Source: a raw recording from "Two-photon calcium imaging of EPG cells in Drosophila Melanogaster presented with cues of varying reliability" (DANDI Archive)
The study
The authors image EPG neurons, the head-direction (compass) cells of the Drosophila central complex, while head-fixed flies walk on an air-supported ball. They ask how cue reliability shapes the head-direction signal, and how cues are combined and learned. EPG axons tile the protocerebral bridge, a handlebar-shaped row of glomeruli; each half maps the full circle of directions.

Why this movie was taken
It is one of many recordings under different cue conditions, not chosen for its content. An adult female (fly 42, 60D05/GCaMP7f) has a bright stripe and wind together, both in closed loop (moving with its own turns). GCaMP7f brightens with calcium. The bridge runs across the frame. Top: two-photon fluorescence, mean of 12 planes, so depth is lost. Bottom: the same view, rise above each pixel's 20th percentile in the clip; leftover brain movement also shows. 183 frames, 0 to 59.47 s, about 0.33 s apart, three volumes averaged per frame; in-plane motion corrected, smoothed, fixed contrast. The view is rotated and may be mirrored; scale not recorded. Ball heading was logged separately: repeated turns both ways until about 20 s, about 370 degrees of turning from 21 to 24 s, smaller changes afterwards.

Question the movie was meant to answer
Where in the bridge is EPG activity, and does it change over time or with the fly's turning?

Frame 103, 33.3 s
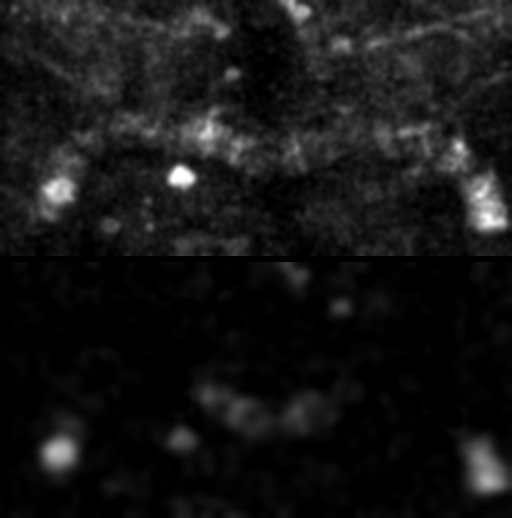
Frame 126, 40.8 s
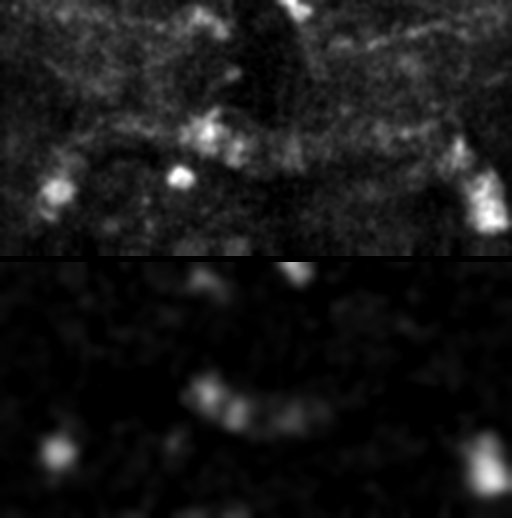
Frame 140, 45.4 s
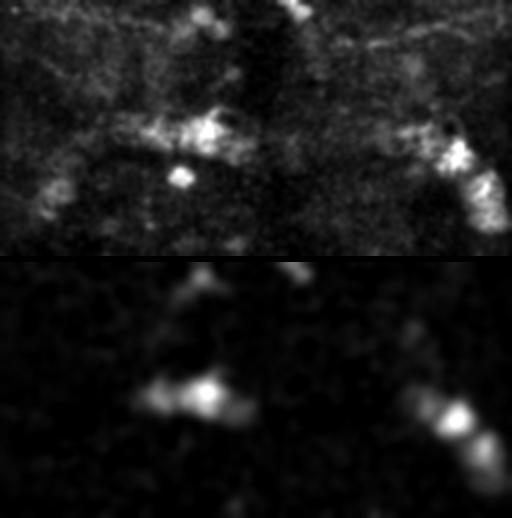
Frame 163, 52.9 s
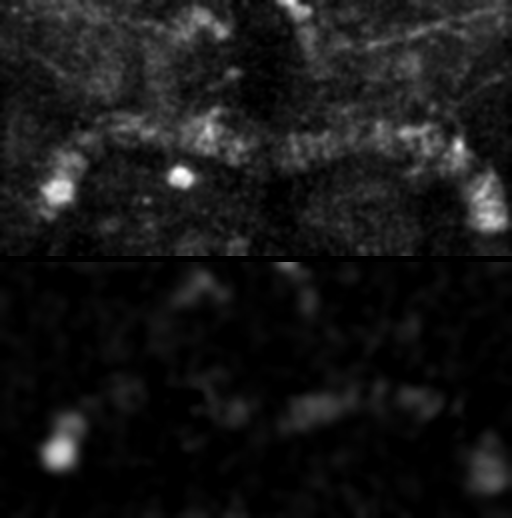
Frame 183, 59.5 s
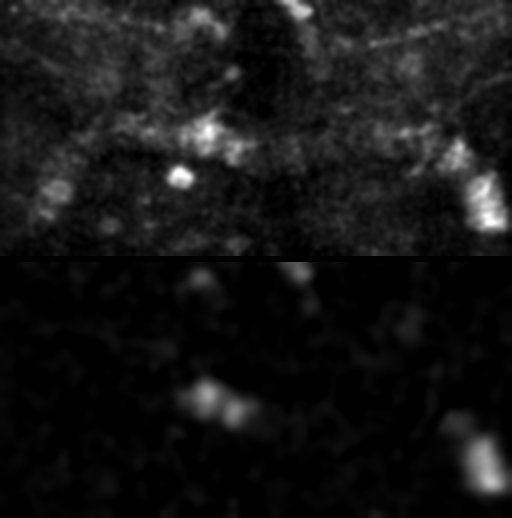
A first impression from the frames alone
EPG bump leaves its place for about 2 s and returns while logged heading barely changes. Seen: between 52.6 and 52.9 s both settled copies collapse and activity appears behind the seam. By 54.2 s the spot is strong, the opposite half is active from inner to middle, and its outer end is silent. By 55.9 s the bump is back near its old place. Logged heading was 457, 455 and 445 degrees at 52.5, 54.0 and 55.5 s. Both copies moved in matched opposite ways and the round body stayed steady, so brain movement is a poor explanation. Inference: the estimate drifted or jumped under stable cues and was then corrected, or two fast opposite turns fell between 1.5 s log samples. A spontaneous departure with stripe and wind both available would be unusual for an anchored compass.

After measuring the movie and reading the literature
Fly's compass signal briefly leaves and returns
For about two seconds the activity marking a fly's sense of direction moved some 70 to 130 degrees away and came back, while a sparse log of its turning showed almost no change; a similar event appears in one of five other recordings, and the cause is untested.

What cannot be tested comes first. Full-rate heading, stripe and nozzle positions and fly video are not available here, so the lack of a turn is inferred from samples 1.5 s apart.

Compass neurons keep one patch of activity that follows heading and appears once in each half of the bridge. The first reader saw both copies leave near 52.9 s and return by 55.9 s. That is confirmed. Both halves shift together by two decoders, reaching about 120-130 degrees in frames 166-168. By frame 167 activity at the old places is near baseline and the new place accounts for almost all of the pattern. The soma, background and upper landmarks stay still. Frames 163-165 look like a mixture of old and new places, so averaging of three volumes may hide a jump or alternation. The return is untidy: frame 171 lies about 145 degrees to the other side.

Was there a matching turn? Logged heading was 457, 455 and 445 degrees. I shifted the log by -1 to +1 s; at every shift tested, at least one of these samples falls on a bump displaced by 73 degrees or more. The log also keeps a 40-degree out-and-back at 42-45 s that the bump follows. This argues against two opposite turns hidden between samples. It does not exclude ball slip, smoothing, or a very brief turn outlasted by the bump, and a cue glitch is untested.

Is it unusual for an anchored compass? Only mildly. In this clip 26 percent of frames differ from interpolated heading by over 60 degrees. After 26 s bump and heading are uncorrelated (r = -0.03, event included), with little turning to track. Three other excursions in the clip do accompany logged turns. A comparable event occurs in 1 of 5 other movies: another fly with both cues, heading -107 at three samples, with a weaker bump. That makes 2 of 3 stripe-plus-wind clips and none of 3 single-cue clips by the strict test, too few to link it to cue type. A looser test adds hits in the wind-only clip and a marginal one in another stripe-only fly.

The source paper treats mismatch as a statistic over minutes; no such transient was found in the passages read. The nearest printed result is bump-heading drift in darkness (PMC5440168). What is left as new is speed, return and two available cues. I read it as a fast case of known loose coupling, about 60 percent likely to lack a matching turn, cause unknown. Full-rate heading and cue position for 51-57 s would decide.

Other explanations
1. Hidden or under-recorded turn (about 22%). For: bump change often exceeds logged change (31-33 s: log -37, bump about -130); Methods smooth position and velocity with LOWESS, though whether this log is smoothed is unknown; ball slip or lifted legs could lose rotation. Against: lag test and the preserved 40-deg swing. A very brief turn outlasted by a lingering bump remains possible.
2. Cue perturbation such as nozzle lag or display glitch (about 12%). Fits a bump that re-anchors. The Fig. 5 protocol gives no programmed shifts in this block. Untestable here.
3. Brain motion, focus, projection or averaging (about 4%). The 12-plane mean hides depth, but opposite changes within each half, mirrored in the other, with static soma do not fit a focus change. Three-volume averaging cannot create a place not occupied in any volume, but it can turn a fast jump or alternation into the mixed profiles of frames 163-165 and the odd frame 171. The 1.5 s excerpt of heading could create the apparent lack of turning (rival 1).
4. Decoder error for the whole event (about 2%): three measures agree.

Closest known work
Nearest: PMC5440168 (opened): in darkness the EPG bump tracks heading 'albeit with some drift', and 'larger, low frequency shifts' are seen, citing Seelig and Jayaraman 2015. Same: bump-heading mismatch. Different: darkness and slow. Left as new: about 2 s, out-and-back, with stripe and wind present, in 2 of 6 clips.
- PMC12321575 (opened): same data set; offset spread over minutes; no single transient in passages read.
- PMC9729112 (opened): slow EPG representational drift in controls over long intervals.
- PMC10881393 (opened): bar jump of 90 deg held 2 s rotates EPG phase about 90 deg; similar size and duration, but imposed.
- PMC13450861 (opened): model in which bump fluctuations represent uncertainty; theory only.
- PMC10060160 (abstract only): drift and reorientation in mouse head-direction cells.

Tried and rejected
- Brain shift, soma or background change, repeated frames: rejected.
- Clock offset from -1 to +1 s: does not remove the mismatch.
- Full rotation through frame 171 instead of a return: not excluded from phase alone; the log shows no full turn and does register a step above 180 deg at 22.5-24 s.
- Intermediate 70-deg position in frames 163-165: not secure; a two-place mixture fits with R2 0.76-0.89.
- Base rate: stable-heading 3 s windows (overlapping, range 15 deg or less) number 83 in 6 movies. The 7.5 s hit in the main clip is the end of an earlier displaced state, not a departure.
- Slope of bump against logged change 0.89, r=0.44: too noisy to predict a needed turn.
- Absolute offsets across this fly's movies: heading is zeroed at each clip start, so not comparable.

